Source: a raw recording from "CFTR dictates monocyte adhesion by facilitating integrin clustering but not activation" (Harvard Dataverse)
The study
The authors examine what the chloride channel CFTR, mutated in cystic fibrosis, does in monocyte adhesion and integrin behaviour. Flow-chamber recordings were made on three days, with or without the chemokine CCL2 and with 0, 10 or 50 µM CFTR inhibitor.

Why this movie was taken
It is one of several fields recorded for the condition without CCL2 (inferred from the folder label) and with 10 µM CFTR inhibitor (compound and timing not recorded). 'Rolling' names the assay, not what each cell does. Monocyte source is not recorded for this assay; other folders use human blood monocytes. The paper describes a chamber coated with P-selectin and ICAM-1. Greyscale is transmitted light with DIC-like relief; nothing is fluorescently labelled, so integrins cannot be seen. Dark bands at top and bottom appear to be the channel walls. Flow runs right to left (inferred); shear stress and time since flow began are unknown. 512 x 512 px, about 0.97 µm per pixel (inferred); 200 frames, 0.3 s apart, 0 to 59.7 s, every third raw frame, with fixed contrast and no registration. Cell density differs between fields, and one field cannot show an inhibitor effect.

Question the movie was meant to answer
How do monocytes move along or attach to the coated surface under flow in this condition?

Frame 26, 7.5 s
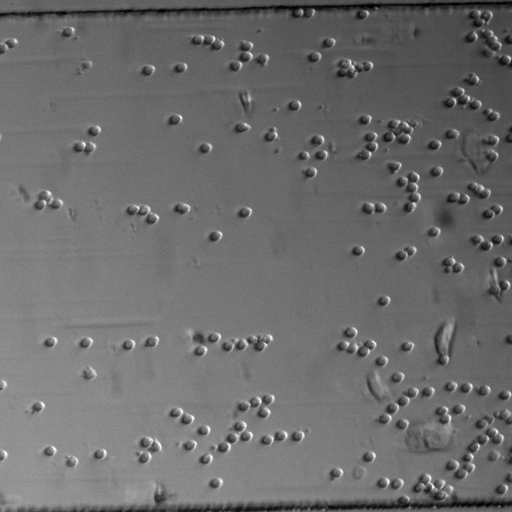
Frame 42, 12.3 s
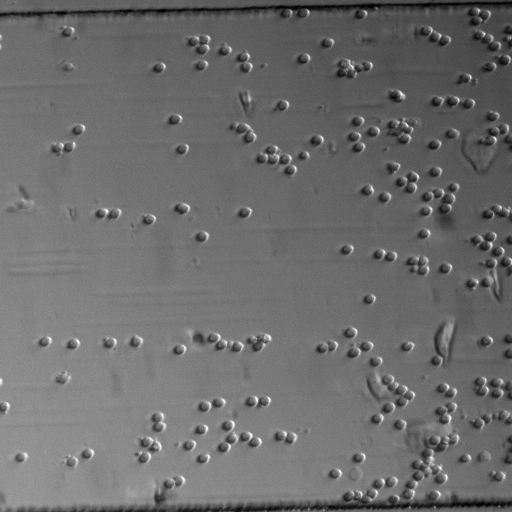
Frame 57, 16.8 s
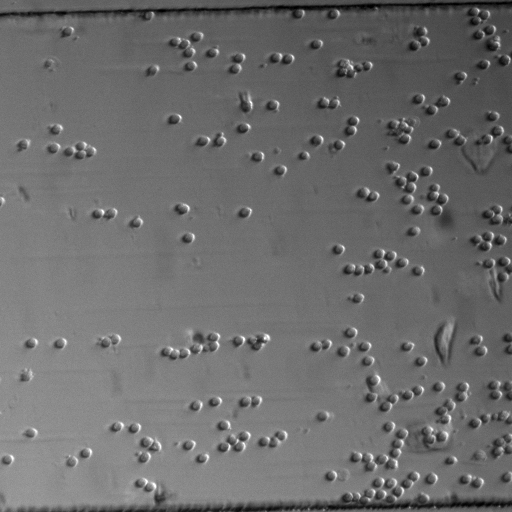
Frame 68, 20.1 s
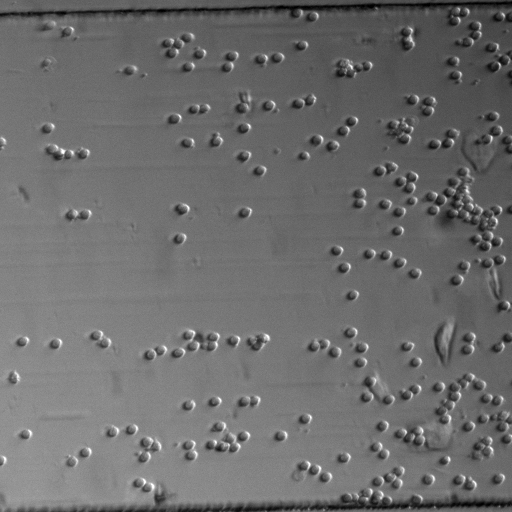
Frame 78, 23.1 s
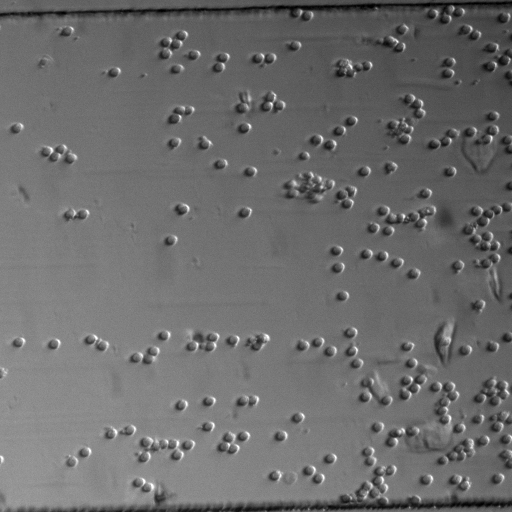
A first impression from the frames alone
An isolated roller drops to about a third of its speed near 30 s and keeps rolling slowly. Seen: this lone cell travels about 60 µm from 6.6 to 30.6 s (about 2.6 µm/s, fairly steadily), then only about 13 µm from 30.6 to 45.9 s (about 0.9 µm/s), without touching a neighbour. Established: in neutrophils, selectin signalling can partly activate LFA-1 and produce slow rolling on ICAM-1. Inference: a persistent step in one cell could be such a switch, which pooled roller speeds in the notes would hide. A ligand-rich strip or locally reduced flow is equally possible.

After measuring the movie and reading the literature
A rolling cell slows briefly, then recovers
One lone white blood cell rolling along a sticky surface really did slow about threefold for some 12 seconds, but it then sped up again, and a small share of other cells make similar changes in either direction, so this gives no evidence of a lasting switch.

The decisive test, blocking integrins or removing ICAM-1, could not be run: no such movie was available. What can be tested is whether one monocyte slowed, whether the change lasted, and whether others do the same.

It slowed. The cell rolls at 2.55 um/s from 6.6 to 30.6 s and 0.78 um/s from 30.6 to 45.9 s, with a break at 31.5 s. No cell is near, immobile cells do not drift and no frames repeat. The spell spans about 40 kept frames, so taking every third raw frame cannot have made it.

It did not last. After nearly stopping at 38-42 s the cell rolled at 1.5 and then 1.9 um/s, before neighbours reached it at about 50 s. Its fast phase was uneven too, and until 6 s it touched a passing cluster, so its time on the surface is unknown.

Such steps are uncommon but run both ways: of 370 long rollers in five movies, 19 slowed and 22 sped up at least threefold. One 10 uM field had 0 slowings in 100. Ten isolated-step tracks viewed by eye showed no evident identity swap.

Several results limit a simple 'noise' reading. Shuffling this cell's steps in 0.3-s or 1.5-s pieces never reproduced the break (0 of 400 each), and 6-s pieces did in 9 of 400. Across all rollers, 1.5-s pieces predict only 4 slowings and 5 speed-ups, 6-s pieces 14 and 14. Rolling speed therefore persists for several seconds in some cells. Only 5 of the other 369 rollers had a break as strong, though this window was picked by eye. Some looser counts lean towards slowing (22 of 260 against 12 of 251; 15 against 8 of 165 isolated stretches), without shown significance. Isolated rollers did not slow at 30-36 s, but dipped at 36-42 s, which may have deepened the near-stop. Same-spot speeds correlate weakly in this movie (r = 0.12, null 0.00 +/- 0.06) and not in the others, so a patch remains possible.

The best reading, by inference, is a temporary slow spell in rolling of slowly wandering speed, from bond number, cell surface or coating. Jerky, fluctuating rolling on P-selectin is known (PMC1839892), though pauses there are about 0.1 s; multi-second spells are what is left over. P-selectin can activate integrins in neutrophils (PMC9692129), so a transient integrin role is possible but untested. The source paper could not be opened. Interest is low.

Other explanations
1. Integrin (LFA-1) slow-rolling state: about 10% if transient, far less if persistent. For: abrupt slowing within tens of seconds, multi-second memory, ICAM-1 described in the chamber. Against: it reverses and speed-ups are as common. Untested: integrins unlabelled, no block, no P-selectin-only surface.
2. Ligand-rich or rough patch at x about 303-320 px: about 13%. For: weak same-spot speed correlation in this movie (r = 0.12, null 0.00 +/- 0.06). Against: none in the other four (0.07, -0.01, -0.06, -0.11); the one other cell at the spot rolled at 1.45 um/s, after 56 s. Too few crossings to exclude.
3. Field-wide fall in flow as main cause: about 5%. Isolated rollers averaged 2.08 um/s at 30-36 s, no fall at the step, but 1.43 (CI 1.15-1.76) at 36-42 s, and track-normalised speed was 0.77-0.91 in four of the windows from 36 to 48 s at about 0.95 or below. For it: in 26 movers compared before and after 31 s the median ratio was 0.58, though picking fast cells inflates this. Another isolated roller also slowed at 31.5 s. Shear was not measured.
4. Tracking, drift, focus or frame splicing: under 2%.

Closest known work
Nearest opened: PMC1839892 (passages), simulation compared with published neutrophil tracks on P-selectin. Same: jerky stop-and-go rolling with highly fluctuating single-cell speed. Differs: neutrophils and simulation; average pauses 0.1-0.16 s, not a 12-s slow spell. Left over: multi-second speed spells in monocytes, which the passages read do not describe.
PMC9692129 (passages; abstract): P-selectin activates beta2 integrins in neutrophils under flow, sub-second locally and within minutes overall. Differs: activation was measured there; no reversible monocyte step in the passages read.
PMC13685610 (passages): related paper on actin cortex and integrin clustering in monocytes; no single-cell speed step in the passages read.
PMC4928115 (not opened; abstract): tether breaking gives forward microjumps, a possible reason for hops, not tested here.

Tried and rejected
Constant speed and smooth drift: rejected. Lasting switch: rejected by recovery after 42-43 s. Memoryless short-step noise: rejected for this cell and too weak for the pooled counts; this went against my first wording, 'ordinary stop-and-go'. Drift, focus, repeated frames: rejected. Field-wide fall at 31 s: not seen, but a dip after 36 s is. Patch: weak hint only. Excerpting: every third raw frame is used, so pauses shorter than 0.3 s are merged, but a 12-s spell spans about 40 kept frames and cannot come from this; one 60-s view cannot show earlier contact time, and a single focal image cannot show the surface below the cell. The reader's choice of one striking cell and window does bias the contrast upward. Limits: only 10 of the step tracks were checked by eye, at ten times each; tracks in crowded areas were not.

